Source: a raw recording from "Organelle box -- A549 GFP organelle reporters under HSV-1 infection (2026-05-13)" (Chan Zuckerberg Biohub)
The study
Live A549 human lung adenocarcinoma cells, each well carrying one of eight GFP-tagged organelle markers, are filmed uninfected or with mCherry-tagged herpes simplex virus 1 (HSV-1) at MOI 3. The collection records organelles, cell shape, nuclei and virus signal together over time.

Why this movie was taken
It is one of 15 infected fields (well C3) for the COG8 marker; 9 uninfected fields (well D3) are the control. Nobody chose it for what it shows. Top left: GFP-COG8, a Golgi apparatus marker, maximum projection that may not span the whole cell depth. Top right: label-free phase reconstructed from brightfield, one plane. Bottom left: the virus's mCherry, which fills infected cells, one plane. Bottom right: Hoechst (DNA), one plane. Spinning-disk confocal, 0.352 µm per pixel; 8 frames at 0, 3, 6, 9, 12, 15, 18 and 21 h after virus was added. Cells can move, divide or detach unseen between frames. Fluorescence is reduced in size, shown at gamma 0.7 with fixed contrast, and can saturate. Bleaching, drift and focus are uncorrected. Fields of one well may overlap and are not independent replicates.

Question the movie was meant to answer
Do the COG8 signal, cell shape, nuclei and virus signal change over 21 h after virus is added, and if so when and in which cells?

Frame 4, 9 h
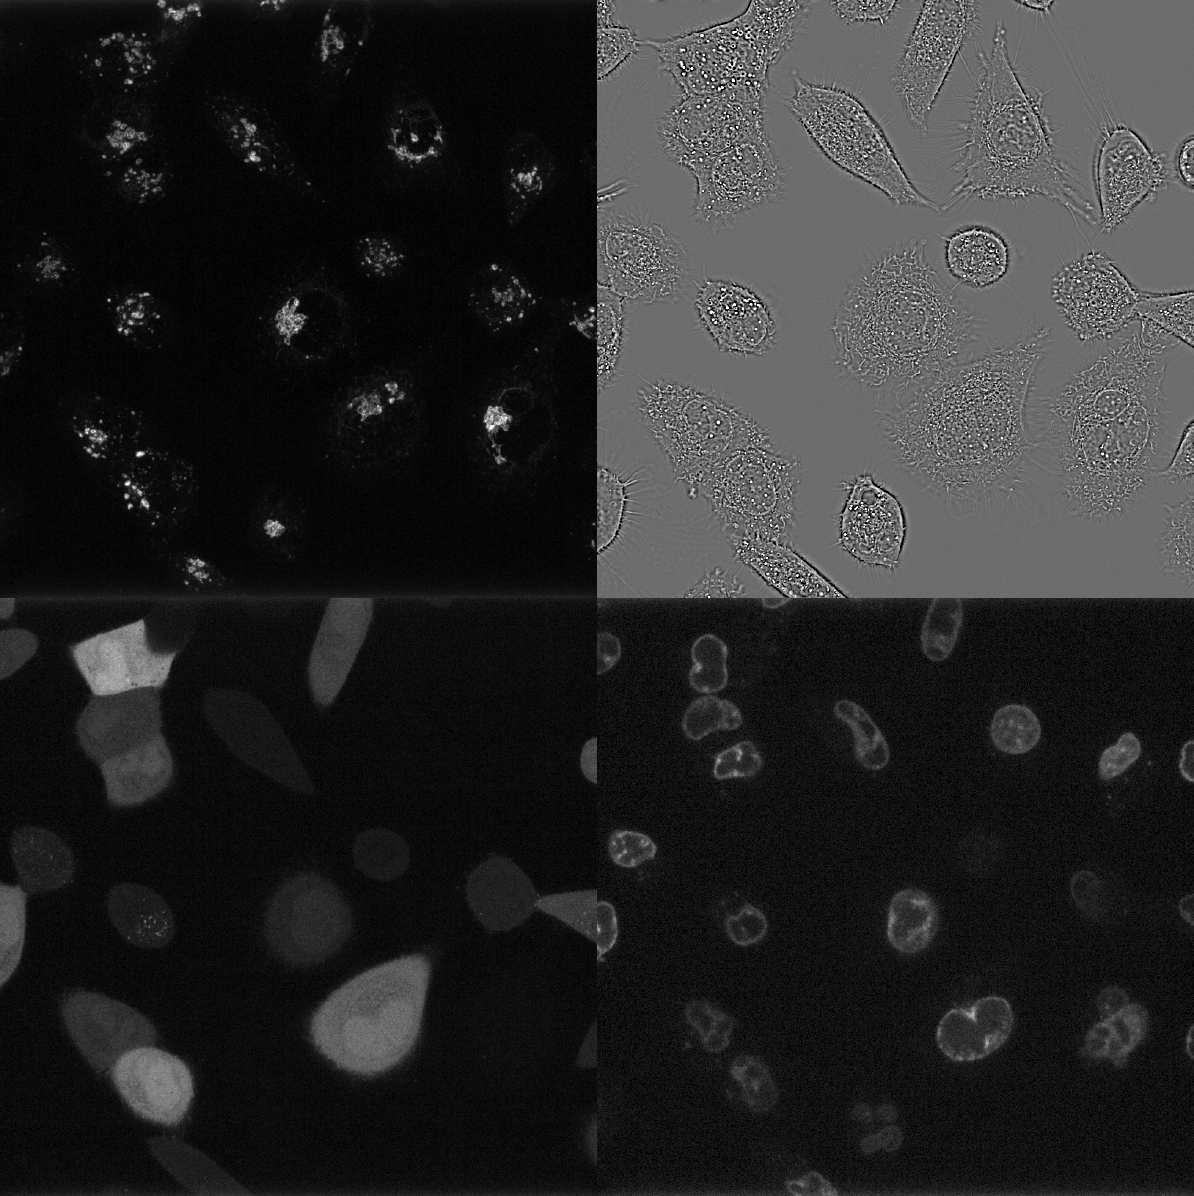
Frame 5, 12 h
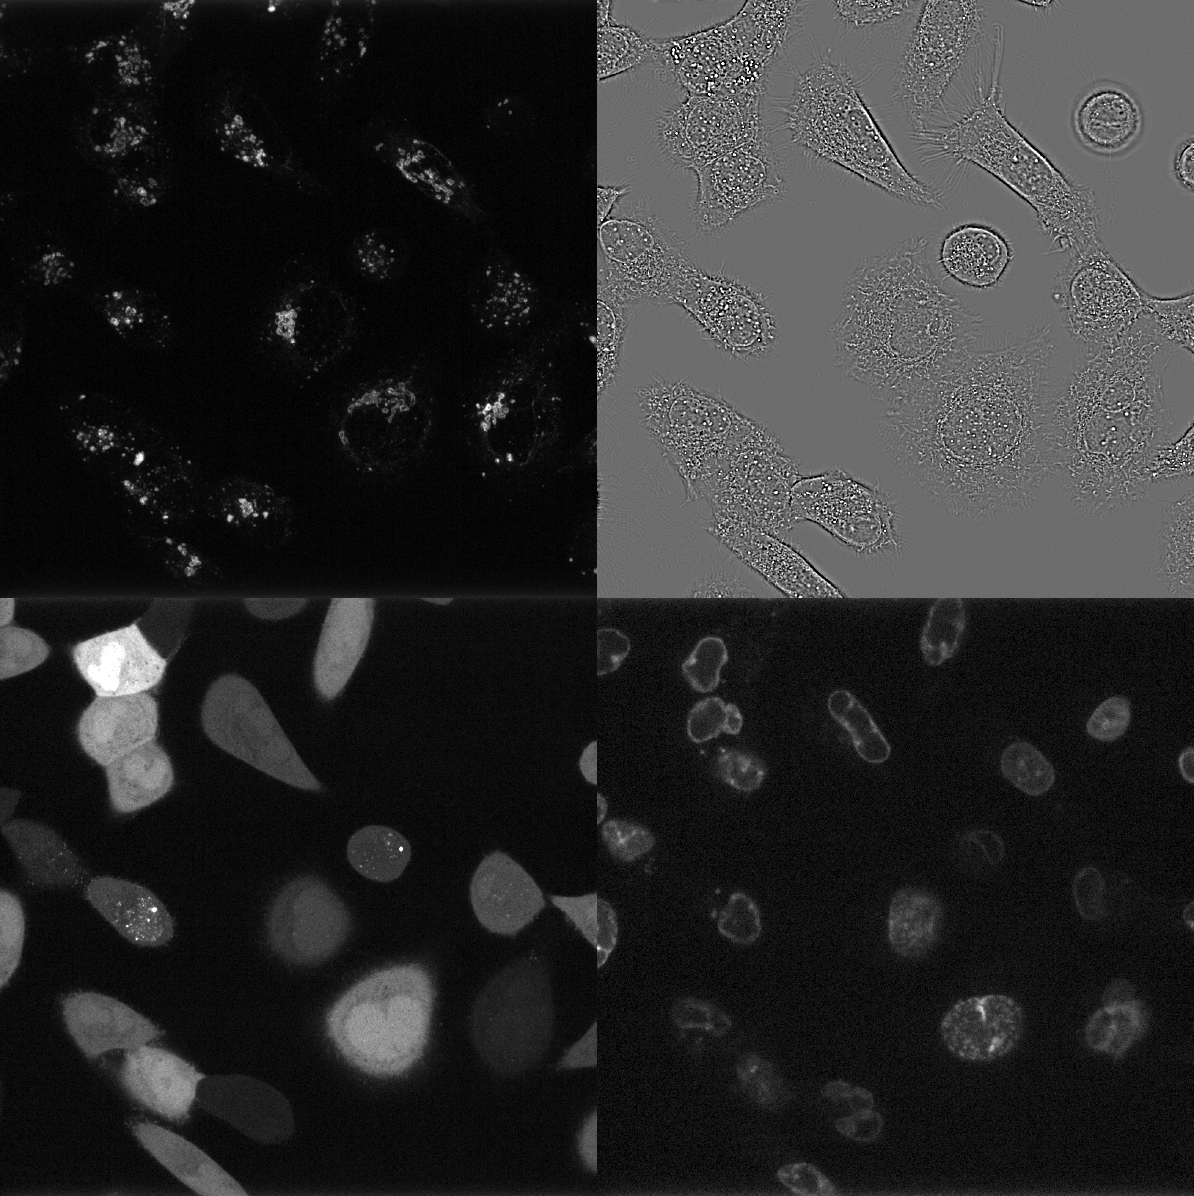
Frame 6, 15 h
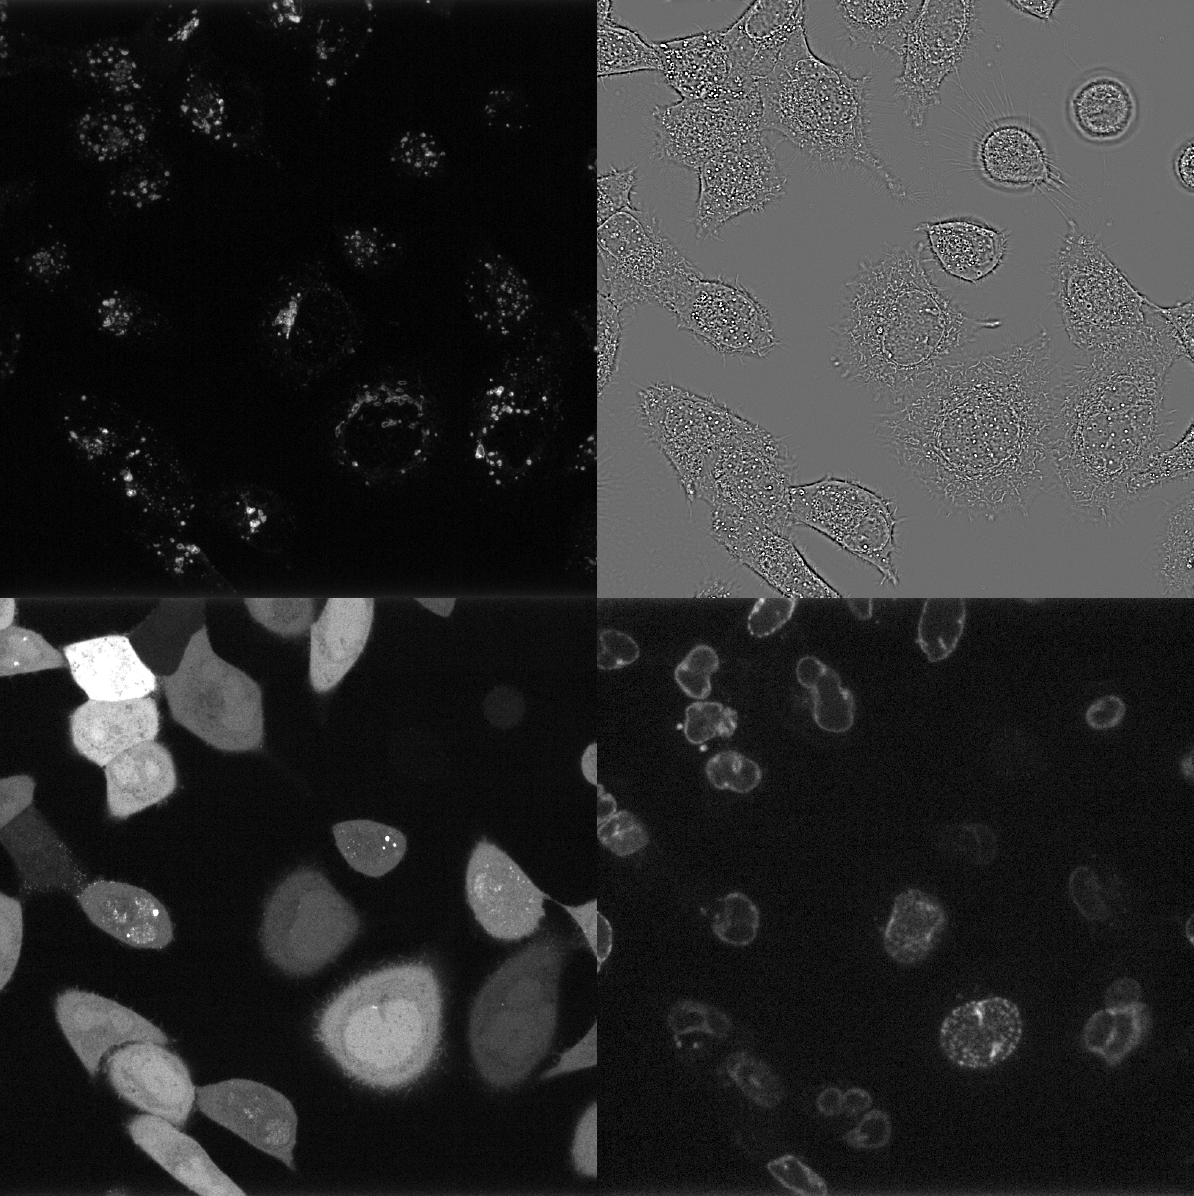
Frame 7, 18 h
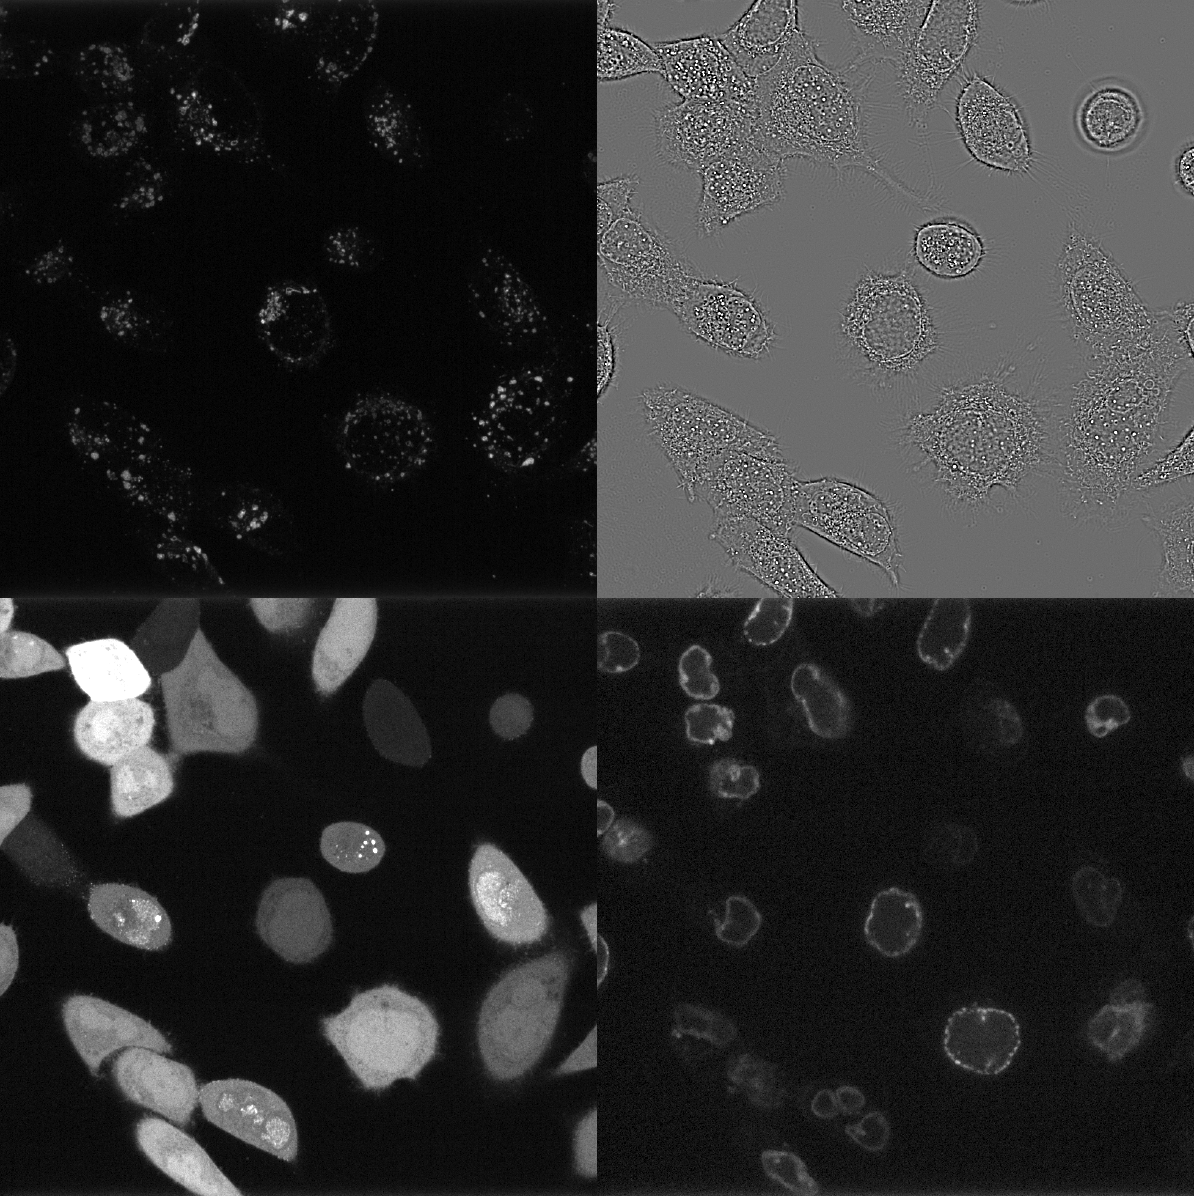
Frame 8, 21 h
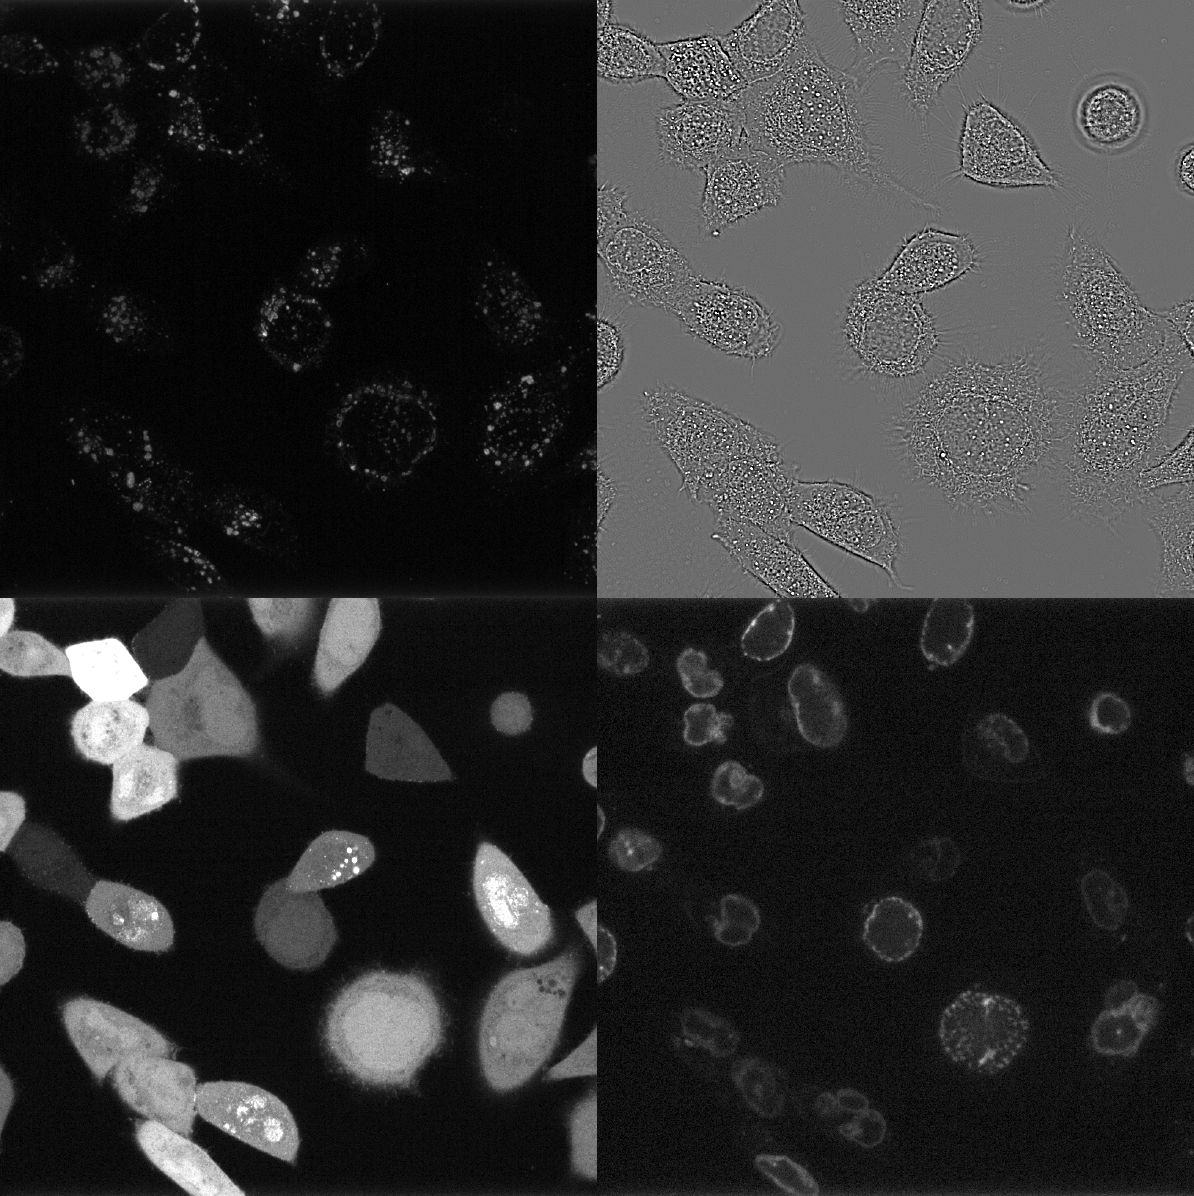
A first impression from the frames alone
A class of infected cells whose viral mCherry plateaus at a low level, even beside very bright neighbours. Seen: at least three cells become weakly mCherry-positive by about 9 h, then stay dim to 21 h while adjoining cells brighten strongly or saturate. The central cell nonetheless gains a sharp DNA rim and dispersed COG8. Inference: this looks like arrested or restricted reporter expression rather than a late start, because the true late starters (the large multilobed cell, the post-mitotic cell) keep rising after they switch on. Possible causes are few expressing genomes, translational shutoff, innate restriction, or chemistry specific to the reporter. Low reporter with full cytopathology suggests that part of the viral programme ran without reporter accumulation.

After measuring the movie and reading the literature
Some infected cells stay dim but look sick
In this herpesvirus film a few cells, 8 of 81 tracked, switch on the virus's red marker, end very dim and have nearly stopped brightening by 15-21 h, yet most dim cells have a broken-up Golgi; they look like the low end of a broad, already known spread rather than a separate class.

Cells infected with HSV-1 differ widely in how much viral reporter they make. The dim cells the reader saw are real, but the evidence for a separate arrested class is weak. Cells ending very dim are not significantly more likely to have stopped brightening than others: 8 of 13 against 24 of 66 (p=0.12). Final levels fit one skewed distribution about as well as two groups (p=0.46), and stopped cells sit at every level from 45 to 868.

Of the three named cells, the central and left cells level off (191 and 80 units at 21 h). The wedge (77) still gained 40% between 15 and 21 h. The central cell is only moderately dim: 22 of 81 cells end lower, and its curve resembles a bright cell's at reduced height. Beside them, neighbours reach 364 or clip near 990. True late starters do keep rising, as the reader said; one of the 13 dimmest cells is itself a late starter.

Dim, nearly flat cells recur in 3 of 3 other infected fields, all from one well, and 0 of 78 nuclei are positive in two uninfected fields. One result favours a separate state: of 27 cells equally dim at 12 h, 11 grew less than 2.25-fold while the others grew up to 11-fold.

Could the data processing produce it? mCherry is a single plane with gamma, clipping and reduced size. I undid the gamma, and clipping hits only bright cells, so it can only understate the contrast. One plane could misstate levels in thin or out-of-focus cells; the needed whole-cell z measurement does not exist, and my area integration failed in touching cells. Sharp edges argue against blur. Neighbour leak fails: one cell stays at 64-70 beside one rising from 381 to clipping. COG8 is a maximum projection that may miss depth, so piece counts are approximate.

Damage in dim cells is common but mixed. Of nine measured, seven have more Golgi pieces than 90% of uninfected cells, five a stronger DNA rim, and four both; brighter cells score 58 and 30 of 62. The strictest Golgi setting gives only 4 of 9. The left cell, one of the named three, lacks a DNA rim.

The nearest paper opened, PMC5676043, already reports large variation in reporter slope and total and about 10% of cells slowing or stopping, mostly after division. What is left as new is the pairing of low reporter with Golgi and chromatin change to 21 h. My reading is the low tail of ordinary variation (about 72%). The cause, whether few expressing genomes, restriction, shutoff or reporter chemistry, is untested.

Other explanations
1) Discrete restricted, abortive or shut-off state: about 12%. For: divergence of cells equally dim at 12 h; BIC. Against: no significant second group, and no significant excess of flat cells. Needs viral protein and genome staining; cannot be run here.
2) Late onset alone: about 4%. Explains other4_c, 1 of 13. Onset contributes: median final level 516 if on by 9 h, 200 if on by 12 h.
3) Focal plane, thickness or area: about 5%. Needs whole-cell z-integrated mCherry, which does not exist (single plane). Sharp edges and uniform fill and no relation of nuclear area to level (rho 0.02, p=0.86) speak against it; area integration leaked between touching cells.
4) Leak or halo from neighbours: about 2%. other4 b stays 64-70 while touching h goes 381 to 989.
5) Bleaching or display: about 1%. Low cells are far below clipping; other cells rise in the same frames.
6) Division after expression began, the published cause of stopping: about 4%. None seen in A or C; not traced in the others, and 3-h frames could miss it.

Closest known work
Nearest: PMC5676043 (opened), Drayman 2017: live CFP-HSV-1 in H1299 lung carcinoma cells; slope and total reporter vary greatly (CV 0.74, 0.88; CV of final level here 0.67), and in about 10% of cells CFP slows or stops, largely explained by division. Same: variable single-cell reporter and plateau. Differs: 12 h of imaging, and no Golgi or chromatin state of stopped cells in the passages read.
PMC6570482 (opened): ICP4 varies about 100-fold among positive cells; low-expressing abortive cells; fibroblasts, mainly 5 h.
PMC10374626 (opened, passages): low cells assigned to abortive infection, intermediate to secondary infection.
PMC12153267 (opened, passages): cells sorted by Venus-Us11 level at 24 h; yield needs a late-protein threshold; not tracked.
PMC7948757 (opened, passages): chromatin displacement and Golgi fragmentation are part of normal HSV-1 progression; stages vary between cells.
PMC5671993 (opened, passages): onset varies by more than 3 h.
PMC10901367 (opened, one irrelevant passage). PMC5138200 (not opened; abstract): few genomes per cell initiate expression.
Left as new: only the pairing, in the same dim cells, of a low reporter level to 21 h with Golgi (7 of 9) and rim (5 of 9) change.

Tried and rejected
Separate class by final level: not better than one skewed distribution. Excess of flat cells among the dim: not significant. Leak from neighbours: contradicted. Watershed whole-cell integration: unreliable in touching cells. Window error: small except near cell or frame edges for other2_r, other4_o and other4_p at some frames. Automatic nuclei: some touching nuclei merge and outlines are generous, so damage counts are approximate; the strictest of four COG8 settings gives 4 of 9 instead of 7-8 of 9. My first report's '5-20% of bright cells' was imprecise and is replaced by measured ratios.

